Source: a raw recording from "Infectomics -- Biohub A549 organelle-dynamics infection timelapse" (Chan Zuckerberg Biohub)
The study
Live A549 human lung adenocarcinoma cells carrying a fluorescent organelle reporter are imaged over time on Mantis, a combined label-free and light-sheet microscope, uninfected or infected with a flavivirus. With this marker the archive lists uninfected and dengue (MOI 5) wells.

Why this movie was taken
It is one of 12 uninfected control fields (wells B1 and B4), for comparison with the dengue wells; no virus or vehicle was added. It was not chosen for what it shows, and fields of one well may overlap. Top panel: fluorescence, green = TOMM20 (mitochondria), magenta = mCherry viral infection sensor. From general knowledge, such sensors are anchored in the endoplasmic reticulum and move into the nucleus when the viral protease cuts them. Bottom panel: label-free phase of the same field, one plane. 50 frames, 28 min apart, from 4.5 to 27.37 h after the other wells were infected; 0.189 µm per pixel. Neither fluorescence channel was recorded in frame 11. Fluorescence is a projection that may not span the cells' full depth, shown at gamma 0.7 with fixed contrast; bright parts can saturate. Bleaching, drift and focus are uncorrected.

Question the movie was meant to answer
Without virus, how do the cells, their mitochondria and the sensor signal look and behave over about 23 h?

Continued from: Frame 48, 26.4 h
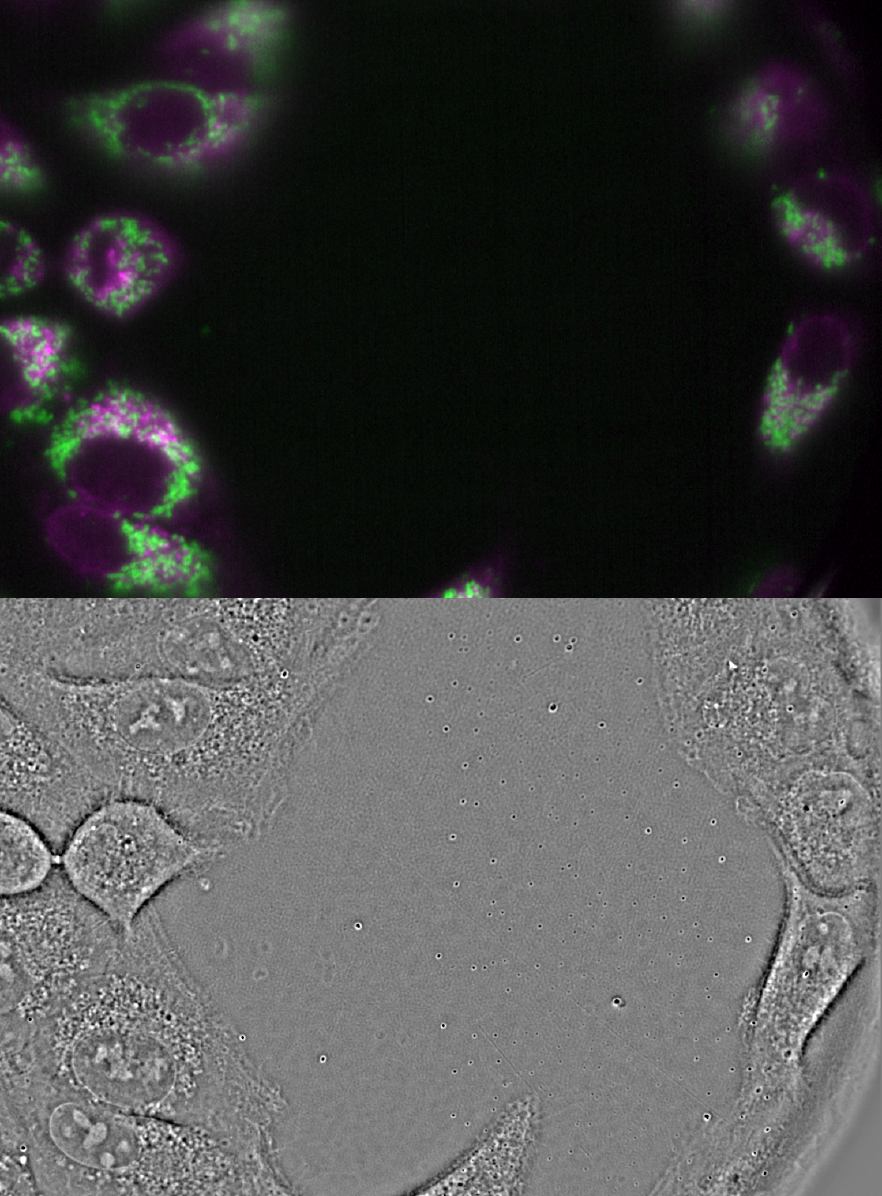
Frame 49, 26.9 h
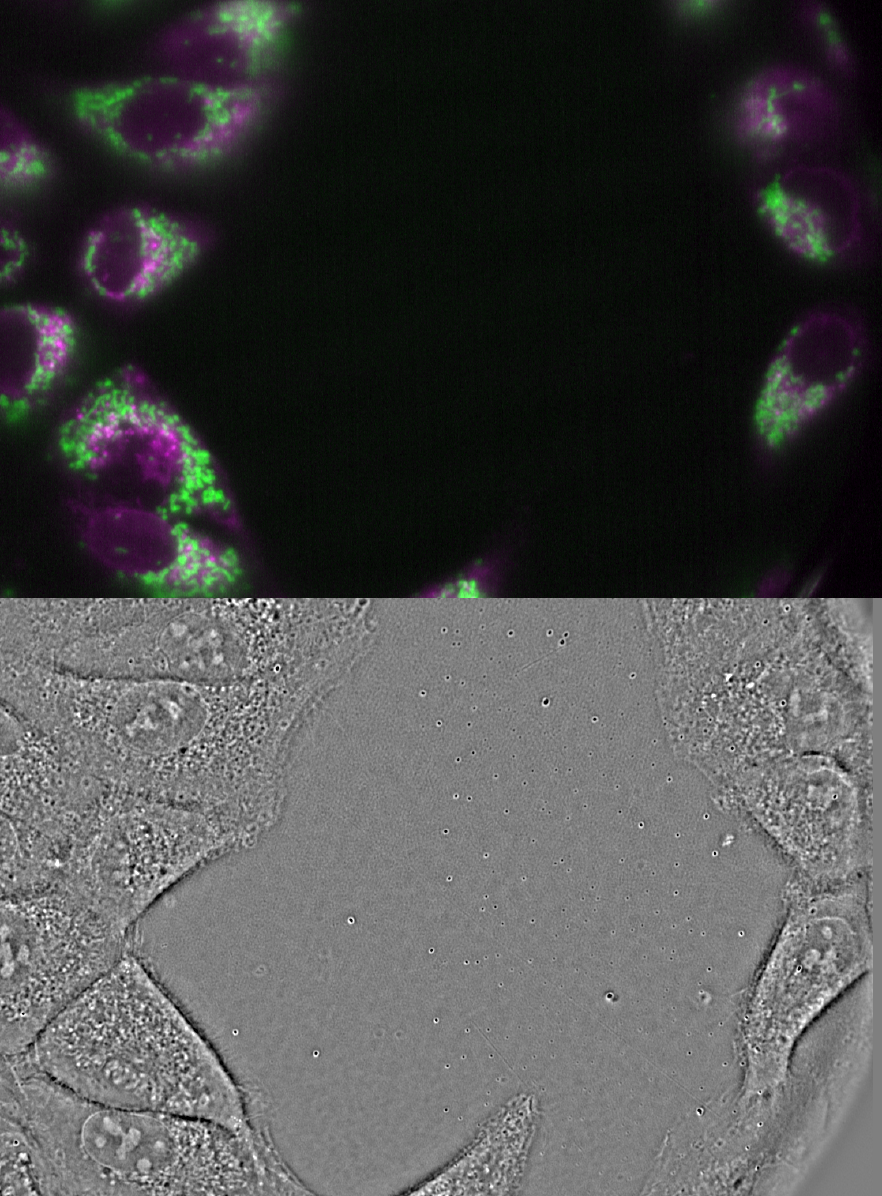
The daughter of the left pair leaves mitosis quickly. Within 28 minutes its rounded body flattens into a spread, tapering cell, and its nucleus reappears as an oval with nucleoli emerging in phase and a sensor rim, as expected if the ER has rebuilt the envelope. Most mitochondria and sensor spots now sit on its gap side, with only a thin strand on the former bridge side. The bridge itself can no longer be traced, but a small bright spot remains where the knot stood, probably the midbody, so abscission is unproven.

The lower-left cell meanwhile loses its broad lamella and draws into a dense, sharp-edged triangle. Its mitochondria become clumps and short pieces, its nuclear outline blurs, and patchy sensor invades the formerly dark nuclear region. This resembles mitotic entry with envelope breakdown, although contraction with ER folding over the nucleus is possible. The signal stays granular and leaves a dark zone, so it does not suggest cleavage.

The cell behind advances its nucleus roughly 6 µm, with weak sensor haze. The right-hand cells change little.

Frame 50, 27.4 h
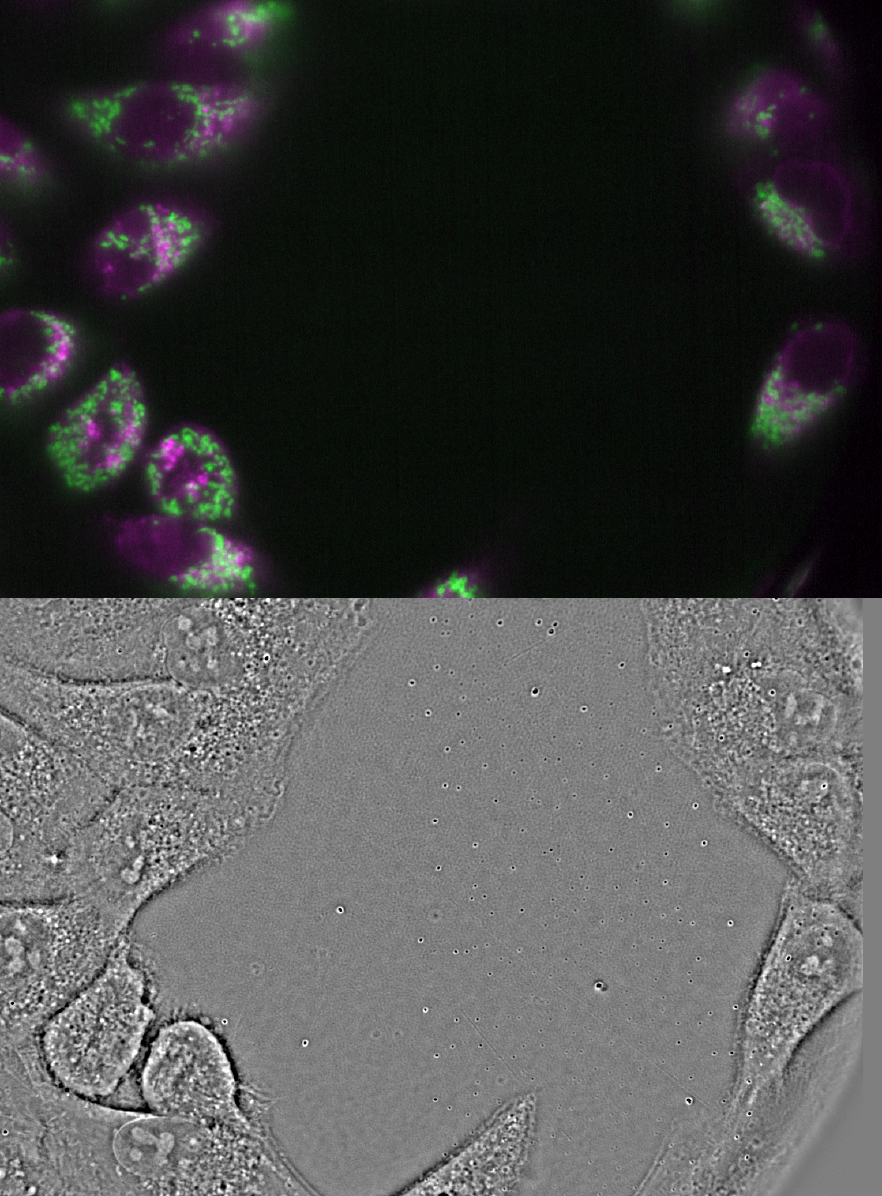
The lower-left cell has divided, which confirms mitosis and replaces the contraction-only alternative. Furrowing fell between frames: within 28 minutes the dense triangle gives way to two rounded cells with fine retraction fibres, and no bridge or midbody is clear, so abscission is unproven. Both daughters inherit abundant mitochondria as short rods and grains around their periphery, consistent with the Drp1-driven fission known from other mitotic cells. Sensor clusters sit further inside, beside small dark zones that may hold chromatin, as nuclear outlines are still unclear. This is probably ER rebuilding around the chromosomes, not cleavage.

The daughter of the left pair stays flat with nucleoli, while some mitochondria and sensor spots now cross its nuclear region, probably above or below the nucleus. The cell behind advances its nucleus roughly 7 µm beyond drift as space opens; its weak nuclear haze persists.

The field ends with uninfected cells migrating and dividing, their mitochondria reorganising strongly, yet no convincing nuclear sensor accumulation.

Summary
These sparse A549 cells spread and migrate by pushing out lamellae, while their mitochondria and sensor-marked membranes, probably ER, are repositioned around the nucleus. Early ruffles often collapsed (4.5–11.5 h). The lower-left cell then travelled about 20 µm until 13.8 h, with mitochondria ahead of its nucleus, before turning and stalling. Cells came to border the gap on both sides by 20.8 h, although shifts of the frame, about 20 µm in all by then, also affected which right-hand cells were in view, and the gap stayed open. Divisions were probable at the right edge (17.1–19.0 h) and in the upper neighbour (21.8–23.2 h), well supported at upper right (21.8–23.2 h), and clear in the left pair (26.4 h) and the lower-left cell (27.4 h). Two further cells at the lower-left edge rounded or retracted briefly (7.3 and 15.7 h), with division possible. The left pair's separate behaviour showed that it was two cells rather than one binucleate cell. In the late divisions, mitochondria became short pieces shared between daughters; one daughter flattened within 28 minutes. The sensor stayed mainly cytoplasmic, rimming interphase nuclei.

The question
The movie answers most of it. Uninfected cells remained motile and capable of division, with no obvious death among the cells followed. Their mitochondria shifted between perinuclear rings, front-facing caps and, around mitosis, scattered short pieces (11.5, 20.8, 25.0 and 27.4 h). Sensor outlined darker nuclei at 4.5 and 20.8 h. Weak nuclear haze varied between cells, notably at lower right at 11.5 h, but no interphase nucleus filled convincingly; the inner clusters at 27.4 h belong to newly divided cells. In a dengue field shown at the same contrast, many nuclei filled by 13.4 h, and most were three or more times brighter than control nuclei by 18 h, so the haze here is baseline. Few complete cells, focus changes and the limited projection prevent firm intensity trends. Frame shifts leave single displacements uncertain by a few micrometres, except relative to other cells.

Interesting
1. Mitochondria often lay between nucleus and advancing edge, but the cap persisted through stalls and the nuclei sometimes caught up. This may reflect microtubule polarity more than local energy demand, although mitochondria do raise ATP at the leading edge of other cancer cells (reviewed in PMC6609229). The pattern is clear, the cause uncertain. Centrosome and microtubule labels, a local ATP reporter and Miro1 depletion could separate these.

2. Dividing cells placed sensor clusters inside a mitochondrial periphery, beside dark zones, at 26.4 and 27.4 h; dividing cells in another control field of this well did the same. ER may gather near spindle poles while mitochondria are partitioned separately. I am fairly sure of the arrangement, less of its meaning. DNA, tubulin and independent ER labels, with volumes every minute, would test it and reveal whether mitosis could mimic cleavage.

3. The lower-left cell stalled and slipped back slightly as the cell behind pressed against its nucleus, then divided. Crowding could have held it, or mitotic preparation could have stopped it first. One case gives low confidence. Cell-cycle reporters and traction measurements across many gap-edge cells, compared with isolated cells, would distinguish these.

